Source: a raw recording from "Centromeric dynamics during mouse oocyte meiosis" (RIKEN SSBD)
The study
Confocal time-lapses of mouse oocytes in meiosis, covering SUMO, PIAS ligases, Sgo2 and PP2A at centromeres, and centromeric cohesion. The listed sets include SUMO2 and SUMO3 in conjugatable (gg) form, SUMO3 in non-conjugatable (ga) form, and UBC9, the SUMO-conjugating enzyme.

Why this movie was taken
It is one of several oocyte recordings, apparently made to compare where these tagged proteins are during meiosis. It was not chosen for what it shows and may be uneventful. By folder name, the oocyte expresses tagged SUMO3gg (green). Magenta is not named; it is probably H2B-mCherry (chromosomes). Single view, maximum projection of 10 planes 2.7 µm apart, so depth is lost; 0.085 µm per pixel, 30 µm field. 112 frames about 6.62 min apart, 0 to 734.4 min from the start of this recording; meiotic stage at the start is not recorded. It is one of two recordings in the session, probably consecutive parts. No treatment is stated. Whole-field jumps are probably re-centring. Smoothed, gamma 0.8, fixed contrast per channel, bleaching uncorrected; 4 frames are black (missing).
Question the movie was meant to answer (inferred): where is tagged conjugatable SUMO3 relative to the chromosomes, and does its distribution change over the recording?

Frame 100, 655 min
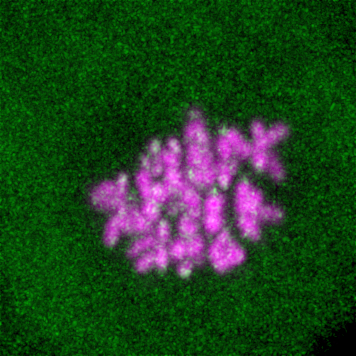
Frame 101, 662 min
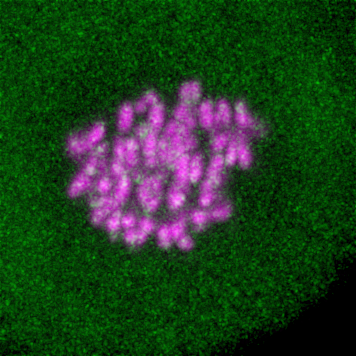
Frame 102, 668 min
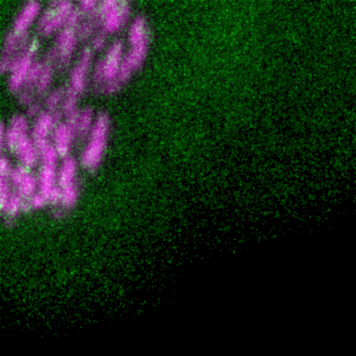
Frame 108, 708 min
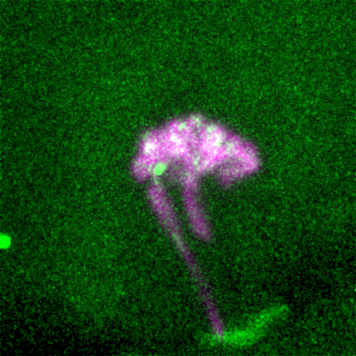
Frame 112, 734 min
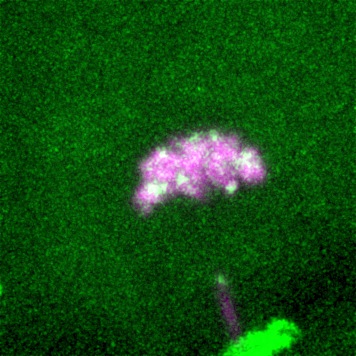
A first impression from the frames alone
A chromatin thread loses its link to the oocyte set but keeps a SUMO3 dot on its free end while shortening toward the cleft. Seen: a thread of about 14 µm reaches the cleft by 701 to 708 min, is separated from the oocyte set by 715 min, then shortens from about 11 to 6 to 7 µm by 734 min with a SUMO3 dot at its oocyte-facing end. Inference: shortening after release suggests the chromatin was stretched. The dot could be a centromere, a break or unresolved entanglement, or a trace of the larger focus at the base. A centromere would imply a whole chromatid or chromosome, whereas a break would imply an arm fragment, so the two have different consequences for the egg.

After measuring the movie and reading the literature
Released chromosome thread shrinks, with a SUMO3 dot
In one of three mouse oocytes filmed through the first meiotic division, a strand of chromosome material reaching the cleft separated from the egg's chromosomes and then shortened towards the cleft, with a small SUMO3 spot at or near its free end in three of four frames; what the spot marks, and why the strand shortened, were not tested.

The key tests cannot be run here: there is no centromere, damage or bridge marker, no z-stack and no view beyond the cleft. What follows is one event in one of three oocytes filmed through anaphase I.

Most chromosomes separate, with long arms trailing towards the closing cleft. After a missing frame, a thread of H2B-labelled chromatin runs from the egg set to the green body at the cleft and ends there. It lengthens from about 13 to 15 µm between frames 107 and 108 with no change in summed H2B, as stretching would give, although the upper start was set by hand. At frame 109 a gap of about 1 µm opens on the egg side, and at 110 the thread is clearly free.

The free end then moves towards the cleft. My script misplaced the tip at 109 on the stub side; corrected, the distance to the cleft is about 11.8, 11.9, 10.2 and 7.8 µm. Shortening is therefore seen in two of three intervals. The cleft end is cropped in three of the four frames, so lengths carry an error of 1 to 1.5 µm.

Recoil is only partly supported. Density along the thread rises 1.4-fold from 110 to 111, but not before. From 111 to 112 the thread loses 20% of its visible H2B at constant density, which fits sliding through the cleft better. Tilt in a single projection with planes 2.7 µm apart could also contribute.

A SUMO3 dot lies at or near the free end at 110, 111 and 112, above every background maximum in those frames, but is not detected at 109. At 108 a weaker spot lies on the thread near where the thick arm meets the thin part. Whether it is the same body is unknown. By eye, SUMO foci tend to sit at leading ends of separating chromosomes, with others along arms. A centromere is my leading guess; a break, a junction or another focus remain open.

The two other movies that reach anaphase I show no such thread; three more end too early.

The probable source, Ding et al. 2018, could not be read. The nearest paper that I opened reports anaphase I bridges in Wapl-deleted mouse oocytes, with none in controls. Arm stretching and recoil is known in yeast (abstract). What is left as new is a SUMO3 dot near the end of one released thread: a real but single and unexplained detail.

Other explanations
1. Thread slides or is pulled through the cleft, alone or with recoil. For: 111 to 112, visible H2B falls 20% at flat density; the polar body side is out of the field. Against: 110 to 111, density rises 1.4-fold. About 0.3 as main cause.
2. Tilt or focus. For: single maximum projection, 2.7 µm steps; 12 to 8 µm needs a tilt of about 50 degrees; coarse planes can change apparent density along a thread. Against: the end recedes in consecutive frames while set and cleft body stay in view. No stack to test it. About 0.1.
3. Still joined to the egg set by material outside the stack or below detection. For: no stack and no DNA-bridge marker; at 109 the density in the gap is not zero. Against: the free end recedes from the set. About 0.1, not excluded.
4. Dot is an unrelated body overlapping the thread. For: free green bodies occur in the field, and no dot is detected at 109. Against: it stays near the moving end in 3 frames, above all background maxima there. About 0.07.
5. Dot comes from the brighter focus near the thread's base at 107-108. For: not detected at 109, so identity across the gap is not tracked. Against: by eye that focus lies in the set and a separate weak spot is on the thread at 108. About 0.15.

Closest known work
Nearest, opened: PMC7147110. Same: mouse oocytes, H2B-mCherry live, chromosome bridges in anaphase I, proposed to come from entanglement, uncleaved cohesin or misrepaired breaks. Differs: 43% of Wapl-deleted oocytes and none of its controls; no SUMO, end dot or recoil in the passages read. What is left as new is only a SUMO3 dot at or near the free end of one released thread.
PMC10654508 (opened): mouse oocyte midbody cap; the green arc resembles it in place and shape; no SUMO or chromatin bridge in the passages read.
PMC12436617 (opened): cites Ding 2018.
PMC5665484 (opened): etoposide arrest in meiosis I; no bridge in the passages read.
PMC8629431 (opened): no match for SUMO or bridge. PMC8013787 (opened): no SUMO passage found.
Abstracts only: PMC2938479 (yeast arms stretch and recoil); PMC8218814 and PMC10435969 (elastic tethers in crane-fly spermatocytes); PMC6226235 and PMC3338505 (ultrafine bridges).

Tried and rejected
Dot at 109: not above background. Bridge at 105: not seen at 8x gain. H2B conservation as proof of recoil: mixed, see above. Chromosome identity from H2B amount: thread H2B is about 0.5-0.6 of one-twentieth of the egg set, but the set overlaps and is partly saturated in a maximum projection and any part beyond the cleft is unseen, so it cannot separate chromatid from fragment. A density neck 4-5 µm from the cleft at 107-108 could be a junction or coarse z sampling; not used. Not run: counting SUMO foci at leading and trailing tips, and a dot test on the second, unattached arm. No later recording of this oocyte was found: the two SUMO3gg '_2_' files are earlier stages.

